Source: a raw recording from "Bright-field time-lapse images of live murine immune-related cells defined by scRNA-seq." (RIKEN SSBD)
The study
The depositors filmed single live mouse cells in bright field, then isolated each with an automated cell picker and assigned its type by single-cell RNA sequencing. One set covers three cell lines (T cell, leukemia, hematopoietic progenitor); the other covers primary peripheral blood mononuclear cells (CD4+ T, CD8+ T and B cells).

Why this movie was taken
It is one of many recordings in the primary blood set, pairing label-free images with sequencing-defined cell types. It shows one primary CD4+ T cell. No treatment, stimulus or control is recorded; medium, temperature and substrate are unknown. Images are greyscale transmitted light (Nikon Ti2-E, 20x objective), one focal plane; brightness is optical contrast and depends on focus, not a reporter. There are 30 frames, 1 min apart, 0 to 29 min. The field is a 32 x 32 µm crop, enlarged 4x (bicubic) to 400 x 400 px (0.08 µm per pixel as shown), with fixed contrast and no frames dropped or averaged. The crop appears to be re-centred on the cell in each frame (inferred), so travel across the dish cannot be read.

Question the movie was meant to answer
What do the shape, outline and internal texture of a live CD4+ T cell look like over about half an hour, and do they change?

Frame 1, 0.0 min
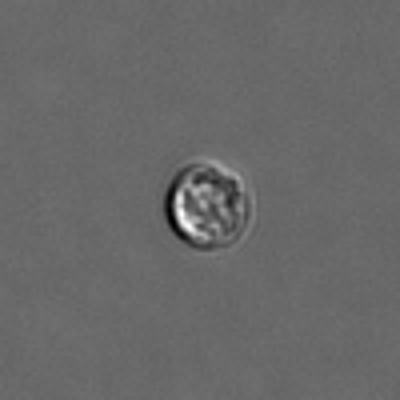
This is a single primary mouse CD4+ T cell, a helper lymphocyte that patrols blood and lymphoid tissue, reading peptide–MHC class II through its T cell receptor. Resting T cells are typically small, with a nucleus of clumped heterochromatin filling most of the volume and a thin cytoplasmic shell holding a few mitochondria and the centrosome. Beneath the membrane, a cortex of actin and myosin, tied to it by ERM proteins, keeps the cell round. When chemokine, adhesion or receptor signals loosen that cortex locally, T cells can polarise, with a protruding front and a trailing uropod. With no stimulus recorded, the movie asks how much this cell's outline and interior change by themselves over half an hour.

At the start the cell is compact and unpolarised, about 7 µm across, which fits a small, probably resting lymphocyte. Its smooth, sharply refracting border suggests an intact membrane, and no lamellipodium or uropod is visible. One stretch of the edge is flattened, with a shallow notch beside a small shoulder, perhaps a ruffle, a weak bleb or a local cortical dent; a single frame cannot separate these. The coarse mottling inside probably combines chromatin clumps with organelles crowded around the nucleus, though without labels and in one focal plane the nuclear boundary cannot be drawn.

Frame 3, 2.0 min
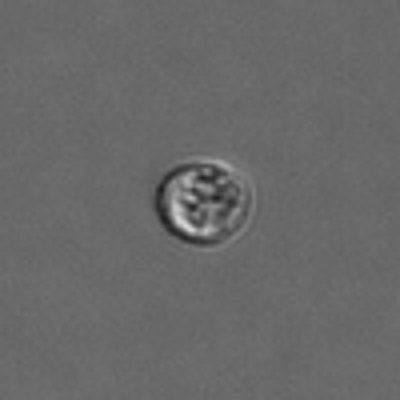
The cell's surface is restless without the cell committing to a polarised shape. The notch and shoulder have gone within the first minute, leaving a smooth contour. By 2 min the cell is slightly oval, about 15% longer than wide, with one side bulging gently outward and no distinct lamellipodium or uropod. This favours a short-lived dent or ruffle over a lasting feature, because cortical actin typically turns over in tens of seconds and myosin tension can pull a small irregularity flat. A loosely attached cell could also have rolled the notch out of view.

The interior mottling is rearranged at each minute. Whole-cell rolling or rotation of the nucleus probably contributes, since compact chromatin would not be expected to reorganise so fast, while mitochondria and vesicles can shift in the thin cytoplasm. A focus change could also alter this texture and the softer border, so the ovality is only a tentative sign of spreading or early polarisation.

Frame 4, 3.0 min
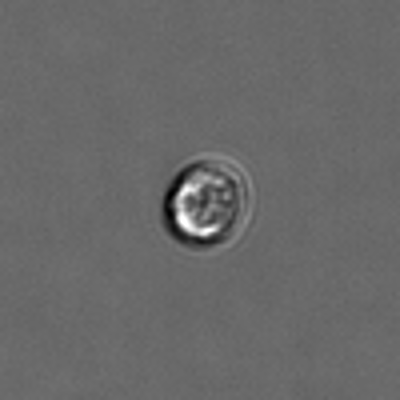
The cell loses its sideways oval within a minute and returns to a compact, nearly round outline about 7 µm across, so it has not kept a polarised axis. The side that bulged gently at 2 min has drawn in, and the small remaining elongation runs roughly across the earlier one. This weakens the earlier hint of spreading or polarisation, since a cell building a front would be expected to hold and extend that side. Actomyosin tension in the cortex probably pulled the bulge back, although an oval cell tipping or rolling on a weak attachment would give the same change of axis.

The heavier rim, bright inner crescent and extra fringes suggest that the cell now sits at a different height relative to the focal plane, perhaps because it rounded up or tilted. The interior pattern has changed again and looks softer, which that shift could explain without any reorganisation of chromatin or organelles. The border remains continuous, with no bleb, lamellipodium or uropod visible.

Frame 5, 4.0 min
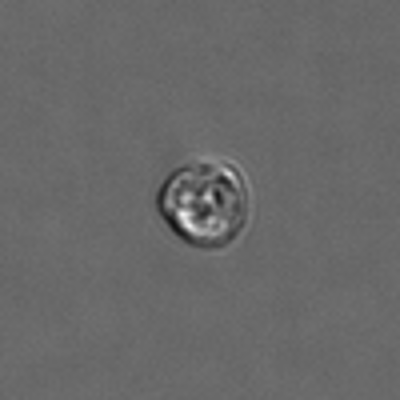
The cell deforms its cortex locally but stays compact, about 7 µm across, and still commits to no front or rear. One flank now meets its neighbour at a blunt corner, with a straightened stretch of border beside it, where the outline at 3 min was evenly curved. Uneven actomyosin tension could flatten one stretch while a slightly slacker one pushes out, although a slightly non-spherical cell turning on a weak attachment would look the same. The corner is too blunt and shallow to call a lamellipodium or uropod, and only persistence would make it a candidate front.

The heavy rim and bright crescent have weakened and interior detail is crisper, so much of the softness at 3 min was probably focal height. A dark, elongated body roughly 1 µm long now stands out off-centre, with another dark patch nearer the edge. These could be mitochondria, vesicles, chromatin clumps or a surface fold, brought into view by rolling or refocusing rather than newly formed.

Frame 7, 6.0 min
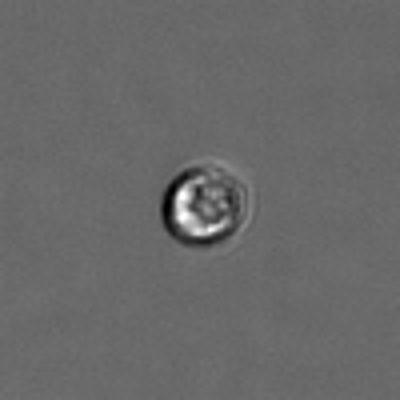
The cell abandons its corner within a minute and is nearly round again by 6 min, so the corner fails the persistence test for a candidate front. At 5 min the irregularity appears elsewhere: the opposite flank is flattened and ends in a small step, which has smoothed out a minute later. Short-lived irregularities at changing sites fit a cortex whose actin and myosin fluctuate locally without the sustained, one-sided Rac and Rho signalling that polarises T cells. A lumpy cell rolling on a weak attachment remains possible.

The dark elongated body cannot be followed past 4 min, so it gives no evidence of a stable organelle position. By 6 min a mottled central mass lies inside a heavy rim and bright crescent. It may include the nucleus, but the crescent resembles the one at 3 min and probably reflects a repeated tilt or height change, rather than cytoplasm gathering on one side. The border stays continuous, with no sign of swelling or lysis.

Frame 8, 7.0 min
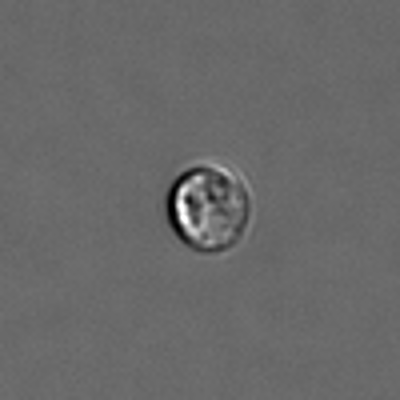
The cell stays compact and unpolarised, easing from nearly round into a smooth, slight oval (roughly 10% longer than wide, still about 7 µm across). Both ends are similarly blunt, with no corner, step or protrusion, so this looks like a small change in cortical tension or a slightly oval cell turning, rather than a front being built. Similar mild ovality at 2 min vanished within a minute, so this one carries little weight unless it lasts.

The interior changes much more than the outline. The compact mottled mass at 6 min gives way to an elongated dark patch along one flank, a cluster of dark spots around a paler centre, and a smoother region in the other half. The thinner rim and narrower crescent point to a change in focal height, and rolling probably brought different organelles or chromatin clumps into view. That weakens the 6 min mass as a marker of the nucleus; the smoother region could be nucleus, but its boundary cannot be traced.

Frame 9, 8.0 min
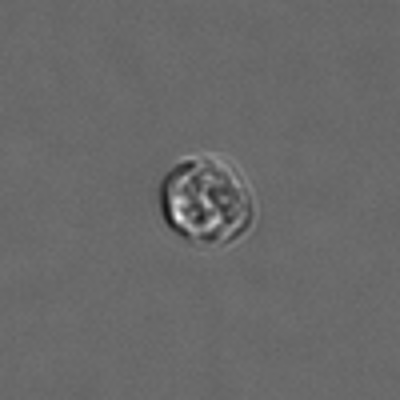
The cell changes more in this minute than in any recent one. The smooth oval of 7 min is gone, replaced by a broader, angular outline about 7.4 µm across, with straightened stretches meeting at blunt corners. Several sites deform at once, and a thin margin now seems to separate the inner texture from the outer edge along one flank. The cell may be flattening slightly, with a slacker cortex letting thin cytoplasm or low ruffles push out around the nucleus. No single side leads, so this is not front–rear polarity.

A focal shift competes strongly with that reading: the heavy rim and bright crescent have weakened and extra fringes surround the cell, which could widen the apparent edge and mimic a margin. The gaps in the dark rim probably come from focus or surface folds rather than membrane rupture, since nothing spills out and internal contrast persists.

The flank patch and smoother region of 7 min are replaced by dark clumps divided by a pale curved band, so that region remains unconfirmed as nucleus. A margin that lasts would favour real spreading.

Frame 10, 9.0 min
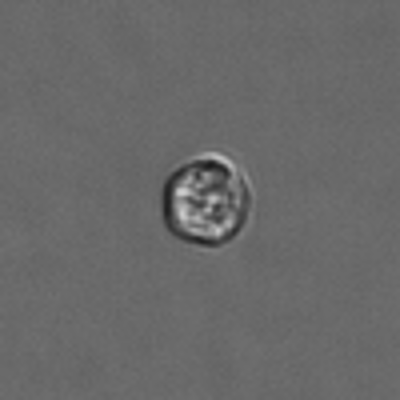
The cell pulls in its corners rather than shrinking, and stays unpolarised. The angular outline of 8 min, about 8 µm along its longest axis, is now close to 7.3 µm in most directions, but the overall footprint changes by only about 1% in diameter. So the 8 min outline was not the start of sustained spreading. The thin margin has mostly gone, and a heavy rim now closes around most of the cell, which supports the earlier view that the rim gaps came from focus or folds, not rupture. Cortical tension may have drawn slack edges in, and a height change could have sharpened the border.

At one shoulder the rim hooks inward, and a thin, fainter border continues outside it along the adjacent flank. This step probably marks a surface fold, a low ruffle or a weak bulge overlapping the cell body. It recalls the notch at 0 min, which vanished within a minute. One flank remains straightened and a blunt corner persists, but neither extends as a front.

The clumps and pale curved band of 8 min give way to finer, scattered mottling, again probably through rolling or refocusing, and the nucleus still cannot be outlined.

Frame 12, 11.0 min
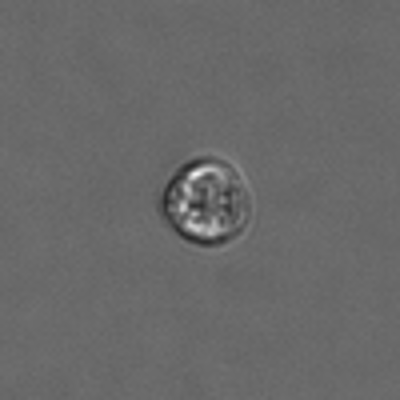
The cell smooths out its shoulder fold and stays compact, still about 7 µm across, without building a front. The inward hook of the rim has opened by 10 min and gone by 11 min, so it behaved like the notch at 0 min: a brief fold or ruffle pulled flat by the cortex, or one turned out of view. The flank that was straight at 9 min briefly bends into a blunt corner at 10 min, then eases into a broader curve.

One feature does last. The flank below the old fold keeps a thin, faint border through all three frames, opposite the heavy rim. Cytoplasm could be thinner there, perhaps where the cell has begun to flatten, but a steady tilt would give the same contrast. Because that side does not extend, it is only a weak hint of asymmetry.

A bright arc and dark clumps around a greyer centre replace the fine mottling. This may be the edge of the nucleus or a new view through a rolled cell.

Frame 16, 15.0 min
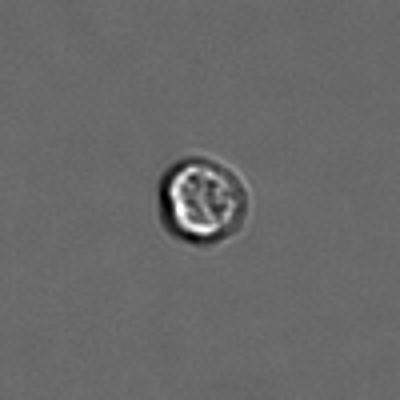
The cell stays compact at about 7 µm and builds no front, while its outline shifts mildly between rounded and blunt-cornered. By 15 min short straight stretches border one flank, without a lamellipodium or uropod, as expected from small, local changes in cortical tension.

The thin-bordered flank now looks less like a cell feature. Its border darkens at 12 min, fades again at 13 and 14 min, then becomes a broad grey band at 15 min. The heavy rim meanwhile stays mostly on the opposite side as the interior pattern keeps changing. A thin region would turn with a rolling cell, so tilted illumination probably explains much of the asymmetry I read as possible flattening at 11 min.

The largest change comes in the last minute: a bright, nearly closed ring encloses dark clumps split by a pale band. The ring could follow the nuclear margin, but a rounded cell lensing light after a height change is more likely. The unchanged size and absence of blebs give no support for apoptotic condensation.

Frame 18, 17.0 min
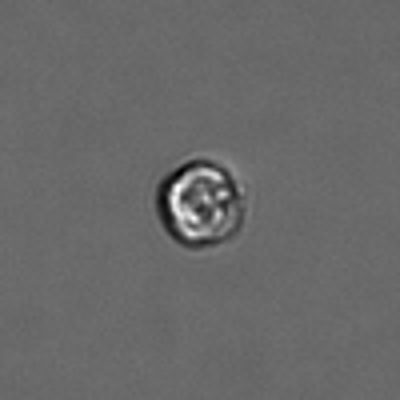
The cell folds or puckers its surface on one flank, but stays about 7 µm across and builds no front. At 16 min that flank has a broad, pale margin, with a faint second line near the edge on its lower part. A minute later the upper part of the margin has drawn in behind a heavy rim. The rim now hooks inward at mid-flank, beside a bright internal spot and a tiny bright speck just outside, while a thinner border continues below. Cortical contraction next to a slacker stretch could make such a step, as could a ruffle or small bleb seen obliquely.

The step resembles the fold at 9 min and again lies opposite the heavy rim. A discrete hook is more than uneven shading, so it is probably a real surface feature, but one that lasts a minute does not make the flank lastingly thin. In nearly every frame so far the heavy side of the rim has pointed within about 20° of the same direction while the interior pattern kept changing. A thin region would turn with a rolling cell, so oblique illumination remains the likelier cause of the steady asymmetry, unless the cell is not turning at all.

The bright ring of 15 min weakens and breaks up at 16 min, then partly returns, which fits lensing better than a nuclear margin.

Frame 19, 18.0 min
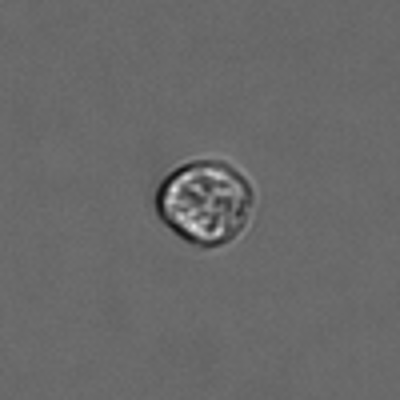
The cell opens out its puckered flank and becomes egg-shaped. The inward hook of 17 min is gone and that side is now broad and blunt, while the heavy-rimmed side narrows to a blunt corner with an almost straight border beside it, much as at 4 min. The cell is about 7.8 µm long across these two flanks but still about 7 µm the other way. The stored fold may have been pulled flat or pushed out by internal pressure where the cortex is slack, while tension straightened the opposite side. Without a fixed landmark, I cannot tell which end moved. A uniform height change would not easily lengthen one axis alone, though an oval cell turning could. Neither end has a thin sheet or separate bleb, so each is at most a candidate front or rear until it lasts.

A short dark streak remains just inside the broad flank near the old hook, perhaps a residue of the fold or an organelle, and the border below it is still thin and faint. The heavy rim and bright ring have thinned, revealing finer mottling across the interior, so focus has probably shifted too, and the nuclear edge remains untraceable.

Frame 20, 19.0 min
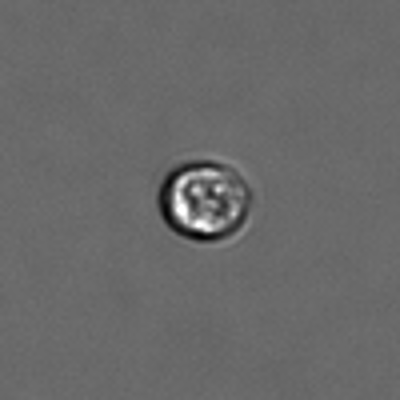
The cell narrows but keeps its long axis. It becomes a smooth oval about 7.6 by 6.5 µm, pointing the same way as the 7.8 by 7.0 µm egg of 18 min, so the short axis has tightened more than the long one and the cell is slightly more oval, not rounder. The broad side has shrunk to a blunt point, and the straight stretch opposite it has curved outward. Cortical actomyosin may have squeezed the cell's waist while evening out its ends, although an oval cell turning could look the same. A common axis over two frames is the nearest approach to persistence so far, but neither end has extended or formed a thin sheet, so there is still no front.

The thicker rim and bright inner arc could mean a taller, more strongly lensing cell, but a focal shift alone could produce them and exaggerate the narrowing, so I would not infer volume loss. The border below the blunt point, faint at 18 min, is now dark, while the faint stretch lies above the point. A faint patch that shifts within a minute is no evidence for a fixed thinner flank.

The dark streak can no longer be identified, leaving fold and organelle unresolved. Coarse dark clumps now surround bright spots, again without a traceable nuclear edge.

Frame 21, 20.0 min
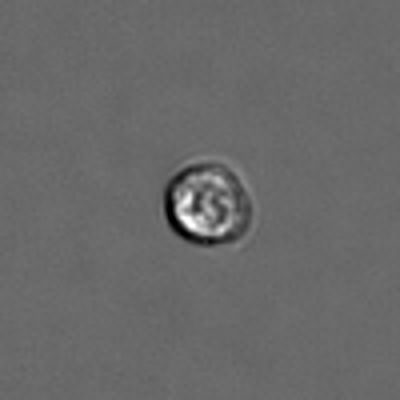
The cell gives up its sideways axis without building a front. It is a little rounder, about 7.4 by 6.7 µm, its long axis has swung toward a new corner, and the blunt point of 19 min has gone. On the side that carried the point the border now runs straight along the upper flank, then turns through a blunt, rounded corner lower down. Between that border and the textured interior lies a smooth grey margin roughly 1 µm wide, with a faint inner line along part of it.

The margin resembles those at 8 and 16 min. It could be organelle-poor cytoplasm or a low fold where cortical tension is weaker, with the heavier rim opposite marking a rounder face. Margins do return to this side, but so does the paler shading, and both could come from tilt or focus. The margin lies within an outline that has not lengthened, so it gives no evidence of an advancing lamellipodium.

Dark bars around a pale, winding band replace the clumps and bright spots, probably through rolling or refocusing, and the nuclear edge remains untraceable.

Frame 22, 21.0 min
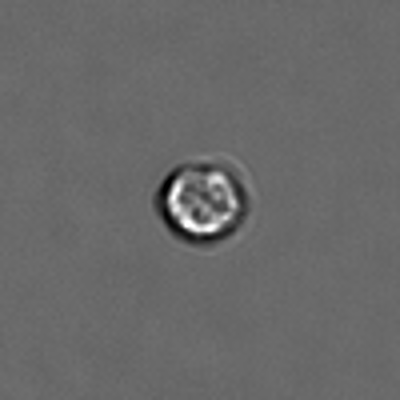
The cell points out again on the heavy-rimmed flank, yet still builds no front. The smooth grey margin of 20 min has been replaced by a darker rim, while a small blunt point, fainter than the rim beside it, juts from the opposite flank with a straight stretch of border just below. The outline is about 7.7 by 6.8 µm, counting that point. Blunt corners with a straight neighbouring border stood at almost the same place at 4 and 18 min, so this flank deforms too, and slackness is not confined to the paler side. Local cortical tension may tighten one stretch and let the next give slightly, but a lumpy cell turning on a weak attachment would carry a bulge round in the same way.

Outside the former margin, a faint arc runs about 1 µm beyond the rim. It could be a very thin fold, though a diffraction fringe is likelier.

Inside, a bright, nearly closed ring again surrounds dark clumps split by pale bands, much as at 15 min. Its return supports a recurring height or tilt that makes the cell lens light, rather than chromatin reorganisation or a newly revealed nuclear margin.

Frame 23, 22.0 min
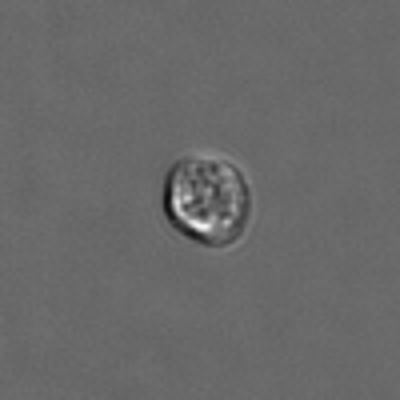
The cell gives up its side point and pushes out gently at a different place, still without building a front. The outline is now about 7.8 by 7.0 µm, little changed from 21 min, but its longer axis has turned by roughly 50°. The heavy-rimmed flank is pulled straight over its lower part and ends in a smooth, rounded bulge with a thin border. Cortical tension may have flattened that flank while cytoplasm pressed into a slacker neighbouring patch, although a lumpy cell turning would also move the bulge round.

The bulge looks smooth and grey, free of the coarse mottling elsewhere. It may hold cytoplasm with few organelles, as may the margin at 20 min, but it needs to last to count as a candidate front.

The bright ring has opened into a crescent along the heavy rim, and fine dark spots fill the interior. This loss within a minute again favours lensing over a nuclear margin. The faint outer arc is no longer distinct, leaving fold and fringe unresolved.

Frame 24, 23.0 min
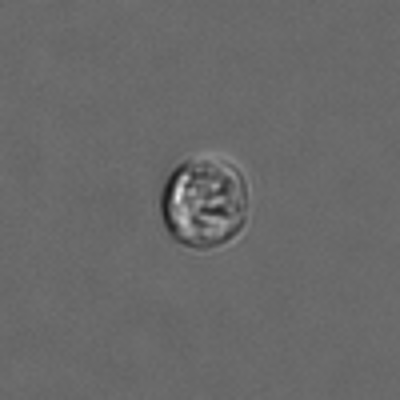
The cell evens out its contour and loses another candidate front within a minute. The flank pulled straight at 22 min now curves outward, and the neighbouring bulge has merged into a smooth oval. Overall size barely changes (about 7.5 by 7 µm), so the cell has redistributed its shape rather than spread or shrunk. A local relaxation of cortical tension could let the flattened stretch fill out as the bulge draws in; a lumpy cell turning would look similar.

Opposite the heavy rim, the border is again thin and faint, with a pale inner line and a small step where it meets the darker lower rim. This resembles the earlier margins and may be a shallow fold or thin cytoplasm, but tilt or focus remains possible.

Dark bars, the longest about 2.4 µm, replace the fine spots. They recall those at 20 min, but cannot be identified as the same structures. Aligned organelles, chromatin clumps or a surface crease are possible, and a changed view is likelier than rapid internal reorganisation.

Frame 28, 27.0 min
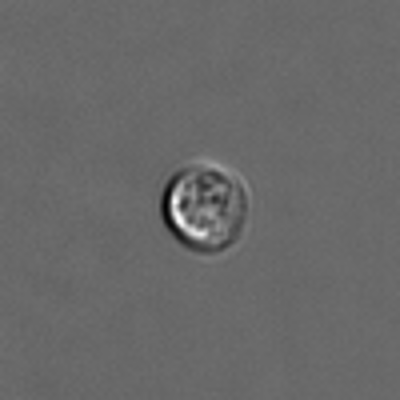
The cell keeps reshaping mildly without polarising, staying about 7 µm across. It is slightly oval at 24 min, then straightens into blunt corners on the lower side opposite the heavy rim at 25 min. At 26 min its long axis has swung sideways and a shallow dent marks its lower edge; by 27 min both have gone and the outline is smoothly rounded. Such short-lived shapes again fit local changes in cortical tension, or a lumpy cell turning, rather than sustained front-building.

The interior may show continuity for once. The near-level bars of 23 min are followed at 24 min by a similar pale streak and dark bar tilted by nearly 40°, and the stripes keep that tilt at 25 min and, more weakly, at 26 min. Turning of the nucleus or the whole cell within one minute, then a pause, would explain this, although chance alignment cannot be excluded. By 27 min only scattered clumps remain. One dark spot may persist from 25 to 26 min, but the nuclear edge remains untraceable.

The thin-bordered side opposite the heavy rim does not turn with the stripes. It shows a pale inner line or grey margin in most of these frames, less clearly at 26 min, and by 27 min the margin is smooth and about 1 µm wide. This could be organelle-poor cytoplasm, but because it keeps its side, tilt or oblique illumination probably contributes.

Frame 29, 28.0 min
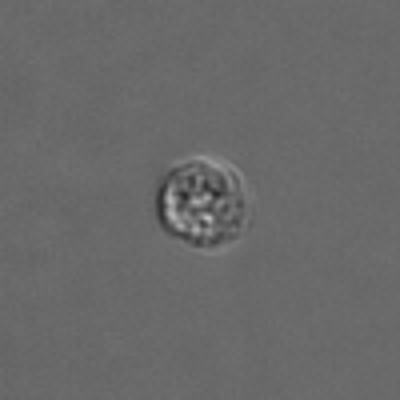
The cell roughens its outline but stays about 7 µm across and builds no front. The rounded contour of 27 min becomes slightly scalloped, with a shallow dent in the lower border on the heavy-rimmed side and a weak corner near the top. Several small sites changing at once fit patchy cortical tension or low surface folds, though a lumpy cell turning could show the same edge.

The smooth margin opposite the heavy rim has not lasted. Its upper part now shows two pale, nearly parallel lines, perhaps a shallow fold or diffraction fringes, while small dark spots reach almost to the edge lower down. This weakens my 27 min reading of organelle-poor cytoplasm there, unless organelles have moved in or rolling has exposed another region.

The heavy rim and bright crescent fade as coarse granularity fills the cell, so a height or focus change probably contributes. The border is faint and broken on the thin side, as at 8 min, but internal contrast persists and nothing spills out, so rupture is unlikely.

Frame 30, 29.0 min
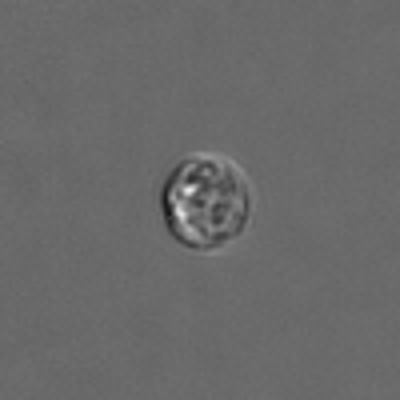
The cell smooths its scalloped border and ends the recording much as it began: compact, unpolarised and about 7 µm across, now a slight upright oval. The lower dent has gone and a dark rim closes much of the faint, broken flank, which further supports focus or folds over rupture. The upper part of that flank stays pale, but the two parallel lines have merged into one soft band. A brief fold may have been pulled flat by cortical tension, or turned out of view.

Inside, fine granularity gives way to coarser dark clumps, a small dark loop around a pale spot near the top, and two bright patches beside the heavy rim. The loop could be a vesicle, an organelle or a surface crease; rolling or refocusing probably contributes.

Over 29 minutes the cell changed shape repeatedly without sustaining a front, uropod or net size change. That fits a viable, probably resting lymphocyte, but cannot separate cortical activity from rolling or identify its subtype.

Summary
A CD4+ T cell that is not receiving polarising signals typically keeps itself round: a tensioned actin-myosin cortex wraps a thin cytoplasm and a large nucleus. This cell stayed compact, roughly 7 µm across, for 29 minutes, while its surface kept deforming and recovering. A notch at 0 min was gone by 1 min. The outline was smoothly oval at 7 min and angular at 8 min, and a fold at 9 min had smoothed out by 11 min. One flank puckered at 17 min, then the cell was egg-shaped at 18 min (7.8 by 7.0 µm) and a narrower oval along the same axis at 19 min (7.6 by 6.5 µm), before the axis swung at 20 min. A blunt point at 21 min, at nearly the same site as corners at 4 and 18 min, had gone at 22 min. The cell ended slightly oval.

No lamellipodium or uropod formed, and no axis clearly outlasted two frames. Local changes in cortical tension probably contributed, but a lumpy, weakly attached cell turning would look similar. Interior mottling changed nearly every minute, probably through rolling and focal height as well as organelle movement.

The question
The movie answers this partly. It clearly shows a compact, round to slightly oval or blunt-cornered cell with a refracting border and coarse, mottled interior. Outline and texture both change within minutes, while overall size and lack of polarity persist. Frames at 0, 7, 17, 21 and 29 min show this: notch, smooth oval, inward hook, side point with bright ring, then granular oval.

The cause of the changes is unresolved, because one focal plane cannot separate cortical activity, rolling and focus, and the nuclear edge is never traceable. Other recordings in the set make the absence of polarity more convincing: one CD8+ cell repeatedly elongates with a knob-like end, and another CD4+ cell crumples and blebs late on, so such shapes would have been seen. Two B cells are also mostly round and mottled, so this appearance alone does not identify a CD4+ cell.

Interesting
1. Notches and folds recur on the flank opposite the heavy rim (0, 9 and 17 min), and corners with a straight border recur on the heavy-rimmed flank (4, 18 and 21 min). They could mark slack cortical patches or a membrane reserve. Confidence in a fixed slack site is low: the heavy rim keeps nearly the same direction all movie while the interior changes, so oblique illumination may decide what is visible on each side. Film cells with labelled F-actin and membrane in 3D, with and without myosin inhibition.

2. The interior loses its pattern almost completely within a minute: neighbouring frames match no better on average than frames at least 8 min apart, whereas some other cells in the set keep some pattern for a minute or more. The possible exception is a set of stripes that turns nearly 40° between 23 and 24 min, then holds to 26 min, which suggests turning. I am confident of the change, not its cause. Label DNA, mitochondria and a few surface points, and image every few seconds; rolling would move all together.

3. A bright, nearly closed ring appears at 15 and 21 min and partly at 17 min. It probably reflects lensing after a shift in height or focus; the cell's footprint was not smaller at 15 or 21 min, which gives no support for rounding up. Confidence is moderate. Focal stacks or quantitative phase imaging, with a substrate-fixed bead, would separate cell height from focus drift.

